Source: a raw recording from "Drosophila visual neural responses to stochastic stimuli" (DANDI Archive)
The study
The authors altered ion channel expression in single cell types of the fly's motion-detection circuit to ask how the timing of excitatory and inhibitory inputs sets the speed tuning of motion detection. Tm3 neurons are excitatory medulla inputs to T4, the direction-selective cells for moving light edges.

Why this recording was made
It is one of many two-photon sessions comparing manipulated and control flies shown visual stimuli; nobody picked it for what it shows. This living female carries RNAi against the potassium channel slowpoke in Tm3 (Tm3_GC6f_sloRNAi). The single grey panel shows optic lobe fluorescence from GCaMP6f in Tm3, brighter as calcium rises (excitation 930 nm). The clip is the start of the session, raw frames 1-780 of 11577, 4 averaged per frame: 195 frames, 0 to 59.69 s, about 0.31 s apart at the stated 13 Hz (the series header says 3 Hz, taken to be an error). Averaging hides faster changes. Smoothed by 1 px, fixed contrast, enlarged 2x; no bleaching correction. Stored frames appear already motion-corrected, so black margins and jumps may occur. Stripes or uniform flicker are probably stray stimulus light. Scale, orientation, layer names and what was shown when are not recorded.

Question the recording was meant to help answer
How does Tm3 calcium activity vary over time during visual stimulation when slowpoke is targeted in these cells?

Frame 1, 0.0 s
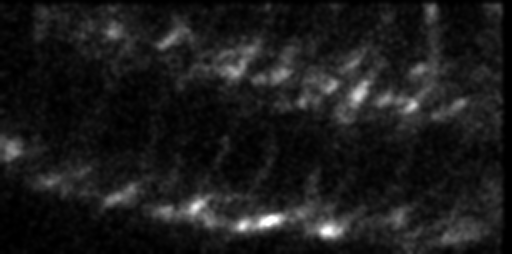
Tm3 neurons repeat across the fly's medulla, each spreading over more than one column. In other work, they take in signals in its outer layers, largely from L1, depolarize to brightening, and release acetylcholine onto T4 dendrites in layer M10, helping T4 compute the direction of moving light edges (PMC5435463, PMC5413067). Slowpoke is a calcium-activated potassium channel that normally helps repolarize neurons. Knocking it down might prolong or enlarge Tm3's calcium signals, or alter them through compensation, and so shift the input timing on which T4 depends. The recording probes how calcium varies in these cells, but one knockdown fly without a control cannot show what the channel does.

Here the Tm3 arbors form two bands of GCaMP6f-bright patches, separated by a dim zone where faint, thin neurites run between them, as expected where axons cross layers with few branches. The thinner band, with its compact bright swellings and an almost empty border beyond, is probably the M9/M10 terminals, and the broader band the outer medulla arbors, though layers are not recorded. Calcium signal is already uneven, with a few terminals far brighter than their neighbours. That could reflect local activity, or differences in GCaMP6f level, resting calcium or focal position. One frame cannot separate baseline from a visual response.

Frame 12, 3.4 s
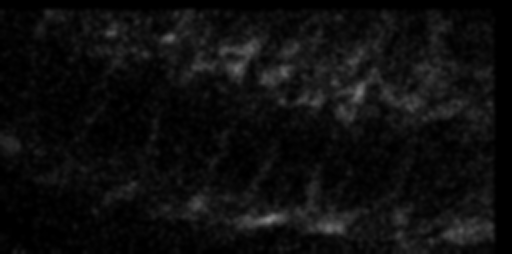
Calcium in the Tm3 terminals probably falls from a raised level at the start of the session. The presumed M9/M10 swellings lose about half of their GCaMP6f signal by 0.6 s, dim further by about 1.2 s, then stay low with small fluctuations. This fast-then-flat course would fit calcium clearance plus sensor decay after a shared depolarization, perhaps at light or scan onset, though stimulus timing is unknown.

The outer arbors dim less overall, and a bright patch beyond one end of the terminal band (the band's end in these notes) loses only about a third of its signal, so uniform bleaching or a simple drop in stray light is unlikely to explain everything. However, the tissue also shifts in the field during the same second, and a change of focal depth could dim some terminals more than others. The brightest terminals at 0 s therefore overstated the later level, although one central terminal remains brighter than its neighbours, suggesting a lasting difference in GCaMP6f level, resting calcium or focus. Without a control, the decay cannot be tied to slowpoke loss.

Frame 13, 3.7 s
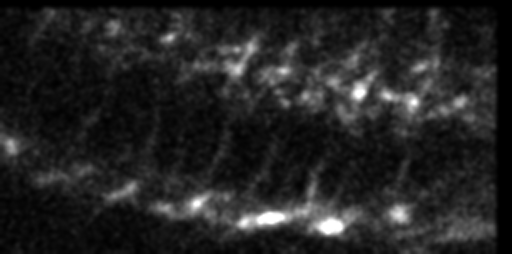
Tm3 terminals across the presumed M9/M10 band brighten together within one averaged frame. Two central swellings reach display saturation, their neighbours gain two- to fourfold, and the outer arbors also rise. A synchronous calcium influx, perhaps after a widespread light increment relayed largely by L1, could do this, since GCaMP6f rises within about a tenth of a second; stimulus timing remains unknown.

The almost empty border beyond the terminals also brightens, about threefold but by less than a tenth of what the central swellings gain. Stray stimulus light, with some out-of-focus signal, therefore probably arrives at the same moment, which supports a light increment but cannot account for the terminal rise. The patch at the band's end brightens too, though much less than the terminals.

Focus is the remaining rival, because the axons and outer branches look sharper than at 3.4 s and the tissue has moved slightly. A small shift would be unlikely to raise every column at once.

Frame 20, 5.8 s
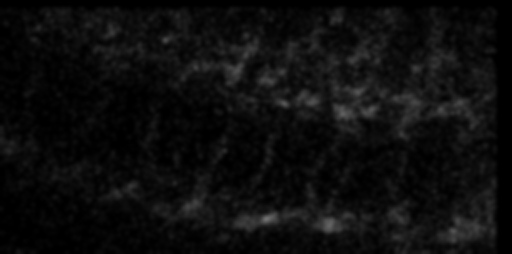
Tm3 terminals complete a brief shared calcium transient while the stimulus light probably stays on. The two central M9/M10 swellings stay bright at 4.0 s, lose much of their GCaMP6f signal by 4.3 s and are low by 4.9 s, then change little until a further dimming at 5.8 s. Background beyond the terminals remains raised until 5.5 s and drops only at 5.8 s, so the terminals fade during what looks like about 2 s of maintained light. That fits the band-pass responses reported for Tm3, which decay back toward baseline after a peak (PMC7069908), with calcium cleared and the sensor unbinding over a few tenths of a second.

Focus alone explains less, because the same swellings and axons remain recognizable at nearly the same positions as they dim.

The outer arbors peak one averaged frame later than the terminals and keep more of their signal until 5.5 s, perhaps because their excitation is more sustained. At 5.8 s arbors, terminals and background dim together, so that last step combines loss of stray light with some loss of remaining drive.

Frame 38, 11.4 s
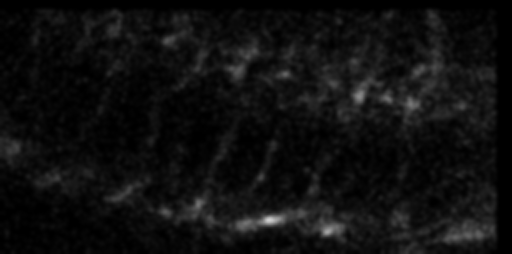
Tm3 neurons produce another brief, shared calcium transient, probably a repeated response to a widespread light increment. GCaMP6f is low at 6.8 s, then by 7.7 s it is high across the presumed M9/M10 terminals, with the same two central swellings saturated, and in many outer arbors. Most of the terminal signal is lost by 8.6 s although background stays raised until about 9.5 s, so the response again fades before the light probably ends. The outer arbors hold more of their extra signal over that period, as in the previous cycle, which supports more sustained calcium there.

The return of the same pattern, about 4 s after the last, makes a chance focus shift a weaker explanation. The patch at the band's end brightens as well, again much less than the terminals.

In the dark intervals the central terminals dip as background drops, then creep up again over about a second. At 11.4 s one central terminal brightens modestly while background is still low. This could be slow recovery of calcium in darkness, but the axons also sharpen, so focus may contribute.

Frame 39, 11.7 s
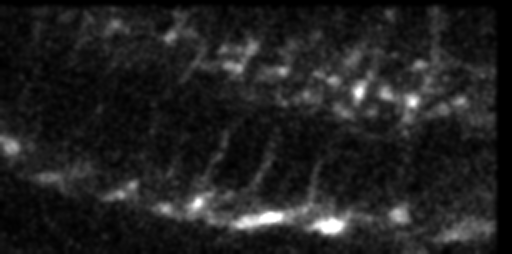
Tm3 neurons fire off a third shared calcium transient, and the roughly 4 s spacing from the rises near 3.7 and 7.7 s now points to a repeating visual drive, probably widespread brightening, though the stimulus record is missing. Background rises with the terminals, whereas it was still low at 11.4 s, so the modest rise then came before the light rather than marking its onset. Within one averaged frame, GCaMP6f saturates in the same two central M9/M10 swellings, and the smaller terminals on either side and many outer arbors also brighten.

The axons between the layers gain little signal, although they look sharper and slightly displaced. Calcium is therefore rising mainly at the arbors and terminals, as expected if voltage-gated channels admit it near synapses, where it would trigger acetylcholine release onto T4. Thin axons also hold less sensor, so their weak change is not proof of low calcium entry.

The patch at the band's end brightens only modestly, little more than the diffuse glow around it. Some focus change probably still adds to the rise.

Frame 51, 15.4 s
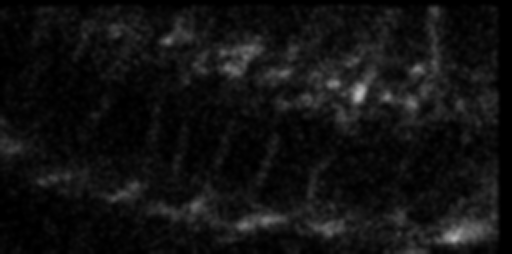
Tm3 neurons complete the third shared transient and return to low calcium. The presumed M9/M10 terminals lose much of their GCaMP6f signal by 12.3 s and are low by 12.9 s, while background stays raised until 13.5 s, so calcium is again cleared before the presumed light period ends. The outer arbors fade more gradually over the same time, but they also change shape between 12.3 and 13.5 s, so part of that slower course could be a depth shift. Terminals, arbors and background all step down at 13.8 s.

By 14.8 s several outer arbors and axons seen at 11.7 s are recognizable again, yet the two central terminals remain dim. A focus change alone would not readily explain this, so a real fall in calcium is more likely.

At 15.4 s some outer arbors, the farthest terminal and the patch at the band's end brighten slightly, with little change in background. This could be slow recovery of calcium in darkness or tissue movement; the central terminals do not share it.

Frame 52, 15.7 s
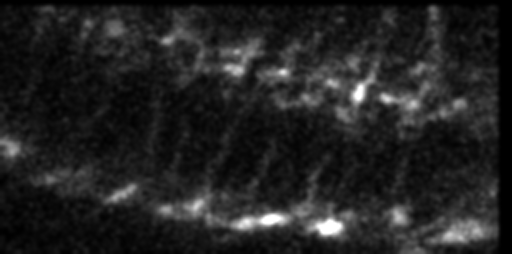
Tm3 neurons begin a fourth shared calcium transient, again about 4.0 s after the last. Rises near 3.7, 7.7, 11.7 and 15.7 s are too regular for chance focus drift, so a periodic visual drive, probably widespread brightening, is now the best reading. Within one averaged frame, the same two central M9/M10 swellings reach display saturation, their neighbours gain GCaMP6f signal and several outer arbors brighten. All along the medulla the terminals rise within about a tenth of a second of each other, with no sign of a travelling order. This fits depolarization opening voltage-gated calcium channels at inputs and outputs together. Saturation hides whether the peaks match in size.

The axons leading to those terminals gain little, and the tissue beyond the band brightens only slightly, so stray light cannot explain most of the rise. The tissue does shift slightly, and fly movements locked to the stimulus could still add a repeating focus change.

The patch at the band's end brightens with the others, by about half, so it shares this onset more weakly than the terminals.

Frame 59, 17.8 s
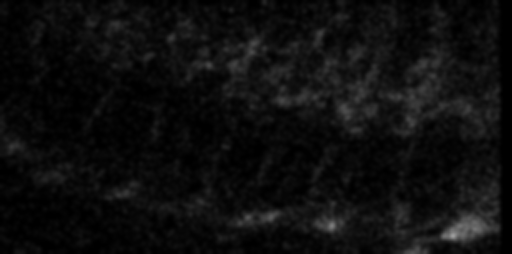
Tm3 neurons end the fourth shared transient with the same fast-then-flat course. The two central M9/M10 swellings are still bright at 16.0 s, lose much of their GCaMP6f signal by 16.3 s, and then hold a plateau far below the peak, as calcium is cleared and the sensor unbinds. The brightest outer arbors also fade by 16.3 s, although the row along their inner edge keeps about half of its rise.

At 17.8 s the arbors, terminals and background between the layers dim together, about 2.1 s after onset, as at 5.8, 9.8 and 13.8 s. A 4 s light cycle that darkens halfway would explain this, by removing stray light and some residual Tm3 drive. The terminal fall at 16.3 s therefore reflects a transient response fading during maintained light, while the inner-edge arbors probably carry a more sustained signal until the light goes. The patch at the band's end follows the transient weakly and fades more slowly than the terminals.

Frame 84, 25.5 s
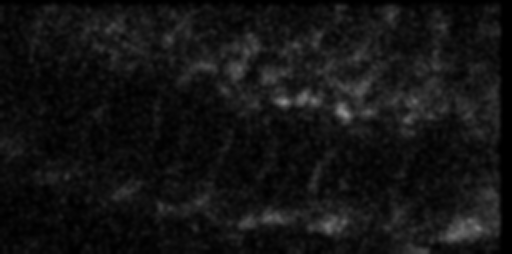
Tm3 neurons keep following the 4 s cycle, with full shared transients at 19.7 and 23.7 s. At each, the central M9/M10 terminals gain two- to threefold GCaMP6f signal within one averaged frame, the other terminals and outer arbors rise with them, and most of the terminal signal is gone 0.6 to 0.9 s later.

Background rises with each transient and stays raised until 21.5 and 25.5 s, supporting a light period of about 2 s followed by darkness. Part of the general brightening is then stray light.

A row of arbors along the inner edge of the outer band behaves differently from the terminals. It peaks one averaged frame later and holds about half of its rise through the light period, after allowing for background, while central terminals hold only about a tenth. This row could be Tm3's M5 collaterals (PMC5435463), with excitation more sustained than the calcium at the outputs. Other patches stand out in darkness at 19.1 and 23.1 s, so small stimulus-locked movement probably also alternates which branches are in focus.

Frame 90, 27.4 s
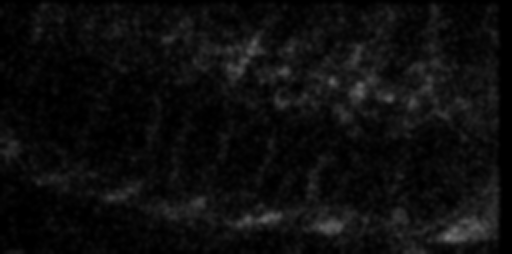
Tm3 neurons pass through the dark half of the 4 s cycle with no shared calcium transient. Background signal drops by 25.8 s, about 2.1 s after the rise at 23.7 s, as in the earlier falls, so loss of stray light again contributes.

The row of outer arbors along the inner edge fades over two averaged frames and hardly stands out by 26.2 s, while an arbor just beside it remains visible. This staggered, local loss could reflect falling calcium as excitatory drive from L1 is withdrawn. Movement is a rival, because axons and other outer branches sharpen at 26.5–26.8 s.

The central M9/M10 terminals dip by 25.8–26.2 s and partly recover by 26.8 s, then stay far below their transient peaks. The same dip and slow recovery follow every earlier light-off, so this is more likely a response to darkening, with residual drive withdrawn and then regained, than a chance focus change. Movement locked to the stimulus cannot be excluded. The patch at the band's end changes little.

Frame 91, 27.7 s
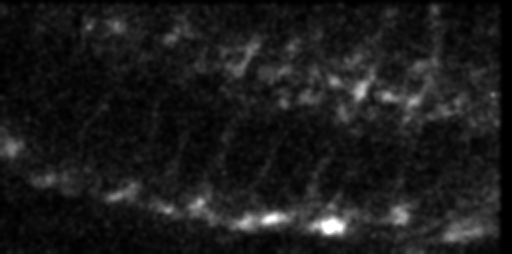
Tm3 neurons produce another shared calcium transient, exactly when the 4 s cycle predicts: 24 s, or six cycles, after the rise at 3.7 s. It is the seventh regular rise in a row, which strengthens the case for a periodic visual drive, probably widespread brightening relayed largely by L1.

Within one averaged frame, GCaMP6f reaches saturation in one central M9/M10 swelling and in the core of the other. Smaller terminals on both sides and many outer arbors also brighten, as expected if depolarization opens calcium channels at input and output sites together. Several unsaturated terminals and the inner-edge arbors now peak roughly a fifth to a third lower than in the first cycle, which could reflect adaptation, slow focus drift or some bleaching. The axons gain little. At 27.4 s the terminals were still low, so there is no early onset here, as expected if the slight brightenings at 11.4 and 15.4 s were not part of the light response.

Background rises too, so stray light adds a little. The patch at the band's end brightens modestly with the rest.

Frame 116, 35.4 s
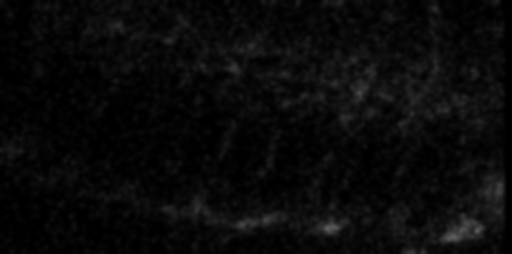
Tm3 neurons return to low calcium, and the shared 4 s rhythm stops after the rise at 27.7 s. By 28.9 s the M9/M10 terminals have lost most of their GCaMP6f signal, while background and the inner-edge row of outer arbors remain raised, as in earlier light phases. Both drop at 29.8 s, consistent with darkness.

At 31.7 s, when the next onset was due, there is no abrupt shared rise and background stays at its dark level, so the periodic drive has ended. The central terminals do brighten modestly between 31.4 and 32.3 s, without stray light. This resembles the slow recoveries in earlier dark intervals, though axons sharpen too and focus could contribute.

Outer arbors and most terminals become dimmest near 35 s, perhaps because Tm3 calcium settles without repeated excitation. The patch at the band's end loses less of its signal, which argues against uniform bleaching, but depth drift remains possible.

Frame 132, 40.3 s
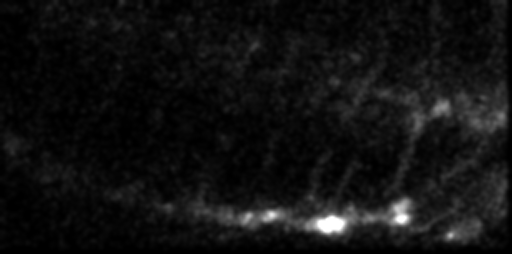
Tm3 calcium stays low from 35.4 to 39.7 s, then rises in a more local pattern. The terminals toward the band's end start first, roughly doubling at 40.0 s, while the rest of the tissue is unchanged.

At 40.3 s one central swelling saturates, its neighbour brightens less, and a previously faint terminal toward the band's end becomes bright. The axon leading to that terminal and the outer arbor above it also gain GCaMP6f signal, while most other outer arbors stay dim. Excitation of a few columns, perhaps by a moving edge or bar, would fit better than another full-field brightening. Visible calcium along the axon qualifies the earlier view that axons gain little.

Thin fibres beyond the band's end also appear with their neighbours, and could be filling with calcium. Movement is a strong rival, because the end patch changes shape and the whole tissue shifts in the field during these frames, so the imaging plane may have moved too. The still-dark background argues against stray light.

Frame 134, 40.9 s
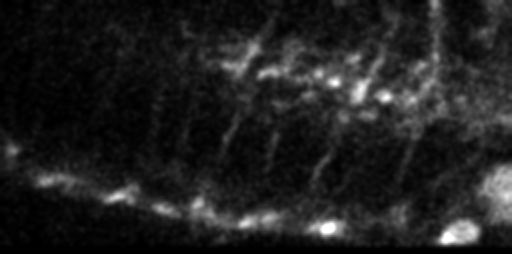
Tm3 calcium rises column after column along the medulla, so the local pattern at 40.3 s was the start of a travelling event. The M9/M10 terminal nearest the band's end is already fading at 40.6 s, when terminals beyond the central swellings gain GCaMP6f signal. By 40.9 s it is dim, the central swelling has shrunk, and terminals at the far end, nearly invisible before, are bright. The terminals reach half their rise one after another over about 0.8 s, from 40.1 to 40.9 s. The outer arbors brighten in the same direction, a few tenths of a second behind terminals at the same place. In other work, neighbouring columns view neighbouring points in space, so a moving light edge could excite them in this order, the timing T4 reads.

The tissue is also moving, so depth changes may add to the brightening, though a tilt would have to pass smoothly through both bands. Two rounded bodies beyond the band's end brighten as well. One is the patch I called a terminal; its smooth oval outline suggests a cell body or large neurite instead, weakening its use as a control for focus or light.

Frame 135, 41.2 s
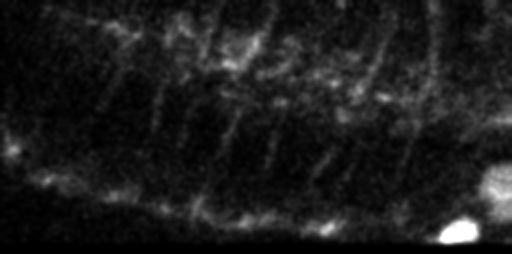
Tm3 calcium is falling in the columns the travelling event has already crossed. Outer arbors nearer the band's end lose much of their GCaMP6f signal within one averaged frame, yet their axons stay visible in nearly the same places. That fits clearance after a brief excitation better than loss of focus alone. The central terminals also dim, and most terminals toward the far end are already fading, while the outermost one is still rising.

At the far end, outer arbors brighten and thin axons appear beneath them, continuing the wave's direction. Arbors here trail terminals at the same place along the band by about 0.3 to 0.6 s, whereas in the earlier shared transients both rose together. A slow relay inside the neurons is therefore unlikely. More probably the axons slant through the imaging plane, so arbors and terminals seen side by side belong to different columns. Depth shift may also contribute.

The oval body beyond the band's end peaks as most arbors dim; a single body cannot show whether it belongs to the wave, is moving into focus or changes calcium separately.

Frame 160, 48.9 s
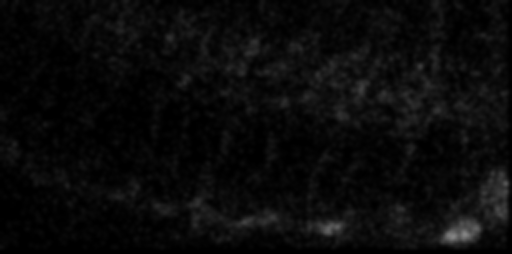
Tm3 calcium falls to a low resting level after the event near 41 s. By 42.5 s, GCaMP6f signal has dropped across outer arbors, axons and M9/M10 terminals, then stays low with small fluctuations and no further transient. In arbors and terminals alike the signal decays with a time constant of about 0.5 to 0.7 s, so neither compartment clears calcium distinctly more slowly.

Many axons and terminals remain recognizable as they dim, so focus loss alone is unlikely. The oval body beyond the band's end fades much more slowly, with a time constant near 1.6 s, and is still above its earlier level at 44–47 s. Large compartments often clear calcium more slowly than thin neurites, so this suggests a cell body or thick neurite that was itself active. The second rounded body drops abruptly at 42.2–42.5 s as the tissue shifts back, so movement probably explains its loss.

In other work Tm3 cell bodies lie outside the outer medulla and Tm axons run through the second optic chiasm to the lobula (PMC6797552). A body beyond the inner layer could therefore be a lobula-bound process or another labelled cell, or the layer assignment could be wrong.

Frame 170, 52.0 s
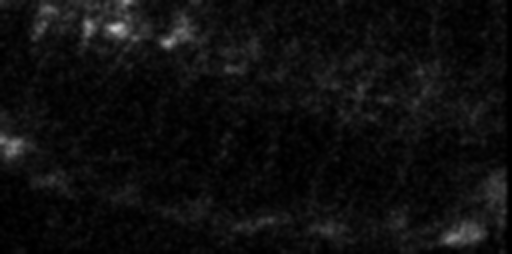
Tm3 calcium rises locally in a few columns at the far end of the medulla, after staying low from 48.9 to 51.4 s. By 52.0 s, several far-end outer arbors and the outermost M9/M10 terminal gain strong GCaMP6f signal, while the central terminals and remaining arbors stay dim. Input and output sites brightening together at one end fits excitation of neighbouring columns, perhaps by a light edge or bar entering their view. The arbors are bright over a longer stretch of the band than the terminals, so the arbors lead here, the reverse of the event near 41 s.

The rest of the tissue, including the oval body, keeps nearly its earlier position and brightness, so a whole-field depth shift or stray light cannot readily explain the rise; a tilt affecting only this end could. That these columns can brighten alone supports the travelling-event reading at 41 s. If this rise spreads toward the centre, it would be moving opposite to that event.

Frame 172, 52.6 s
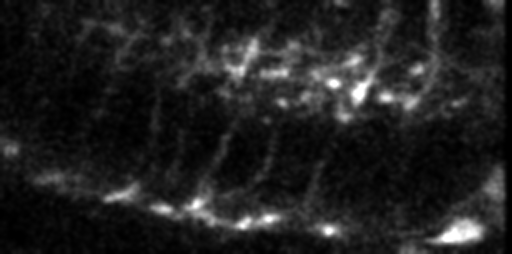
Tm3 calcium now sweeps from the far-end columns toward the band's end, opposite to the event near 41 s. By 52.3 s strong GCaMP6f signal has moved from the far-end outer arbors to the central ones, and by 52.6 s to those nearer the band's end. The far-end arbors and outermost terminal fade behind it, still recognizable in nearly the same places. The M9/M10 terminals brighten in the same order. The arbors lead terminals at the same place by about 0.3 s, whereas near 41 s the terminals led. A lag whose sign flips with direction fits arbors and terminals in this plane viewing different points in space, rather than delay between a neuron's input and output.

Two sweeps in opposite directions fit moving edges or bars better than chance drift, and the tissue hardly moves during this one. Axons and thick neurites rising beyond the outer arbors appear as their columns become active, so they too probably gain calcium. Those neurites may lead to Tm3 cell bodies, supporting the layer assignment. The oval body saturates at 52.3 s, together with central columns.

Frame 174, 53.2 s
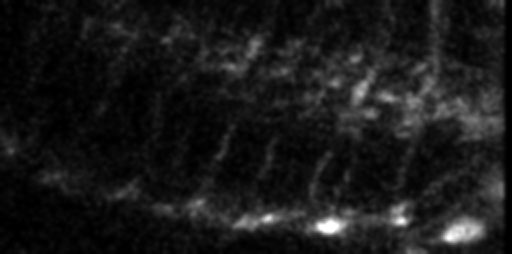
Tm3 excitation reaches the columns nearest the band's end, completing the sweep across the visible medulla in about 0.9 s. At 52.9 s a terminal that was dark at 52.6 s appears close to the oval body, the terminal before it saturates, and outer arbors at this end gain GCaMP6f signal. Central arbors and far-end terminals fade behind the front, as expected if a light edge or bar moves on and calcium is cleared.

By 53.2 s most outer arbors have dimmed, yet the last two terminals stay bright and the axon to the newest one becomes clearer. Those terminals were excited later than arbors at the same place, and once falling they lose signal at a similar rate, so this does not show slower clearance at output sites.

The oval body fades much more slowly than arbors and terminals, as it did after the event near 41 s, which fits a large compartment clearing calcium. Some shift in focus may add to its changing outline, but cannot easily produce this ordered progression.

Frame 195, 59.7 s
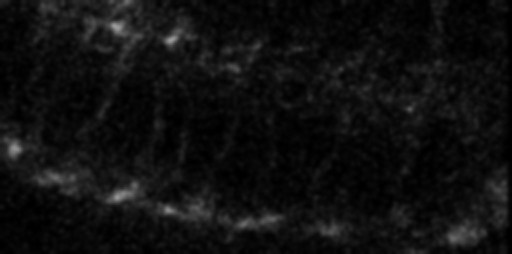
Tm3 calcium falls to a low level after the sweep, then rises again in the far-end columns. By 54.2 s the last two terminals have lost most of their GCaMP6f signal along with the outer arbors. Signal stays low through 58.8 s, with faint axons still recognizable and only small fluctuations.

At 59.1–59.4 s the outermost M9/M10 terminals brighten first, while central terminals remain at rest. By 59.7 s terminals progressively nearer the centre rise, as do far-end outer arbors and axons, while the terminals and arbors nearest the band's end are unchanged. The order points to another sweep starting at the far end and moving toward the centre, as at 52 s, probably driven by another moving edge or bar.

This time the terminals brighten no later than the far-end arbors, so the stimulus may cross the eye at a different angle, or a slight tilt may add to the rise. The recording ends before the front crosses the medulla. Without a control, the clearance cannot be attributed to slowpoke loss.

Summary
Tm3 neurons carry brightening signals, largely from L1, from outer medulla arbors to M9/M10 terminals, where in other work they excite T4. Layer identities here are inferred.

After an opening decline in GCaMP6f signal, partly confounded by tissue movement, Tm3 arbors and terminals produced seven shared calcium transients, every 4.0 s from 3.7 to 27.7 s. All columns rose together, within about 0.1 s. Terminals lost most signal within about 0.6–1.2 s, although raised background suggests the light lasted about 2 s; inner-edge arbors held about half of their rise until it ended. No transient came at 31.7 s, so the rhythm had stopped.

Activity then became local. Excitation crossed the columns toward the far end at 40.0–41.2 s and back at 52.0–53.2 s, taking about 0.8–0.9 s, with low calcium between. A third event began at the far end at 59.1–59.4 s and was moving toward the centre when the clip ended. Moving edges or bars would explain this order. The tissue moved most during the first sweep and little during the second.

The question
Partly. Tm3 calcium varies in two ways: shared, regularly spaced transients, and ordered column-by-column activation (52.0–53.2 s is strongest; 40.0–41.2 s has the same smooth order but coincides with movement). Between events it is low, with a small dip and slow recovery after each light-off. After the sweeps, arbors and terminals decay alike, with a time constant of about 0.5–0.7 s.

The link to visual stimulation is inferred from timing, order and stray light, because the stimulus record is missing. Saturation hides peak size and averaging blurs kinetics. The clip from a control fly shows a different pattern, alternating every 10 s or so, so it offers no matched response. The movie cannot show how slowpoke loss changes amplitude, decay or T4 input timing.

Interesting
1. Terminal calcium fades during the presumed light period, whereas inner-edge arbors peak about 0.3 s later and hold about half of their rise. Band-pass responses are reported for Tm3 (PMC7069908); here inputs may stay excited while outputs adapt or are inhibited. Moderately likely, though stray light, focus and layer identity are uncertain. Test: record stimulus timing, vary step length, and block inhibitory input in slowpoke-RNAi and control flies.

2. Terminals lead arbors at the same place by 0.3–0.6 s in the first sweep and trail them by about 0.3 s in the second, with no matching lag in the onset of the shared transients. The imaging plane probably cuts columns obliquely, so this is a difference in viewed position, not slow conduction. Fairly likely. Test: trace single labelled Tm3 cells and image both compartments during edges in several directions.

3. The oval body near the band's end brightens in both sweeps and only weakly with the shared transients, and fades with a time constant near 1.6 s. It could be a cell body, a lobula-bound process or another labelled cell. Moderate confidence that it is a large active compartment; identity is open. Test: trace it in a z-stack and repeat with volumetric imaging and a red reference.

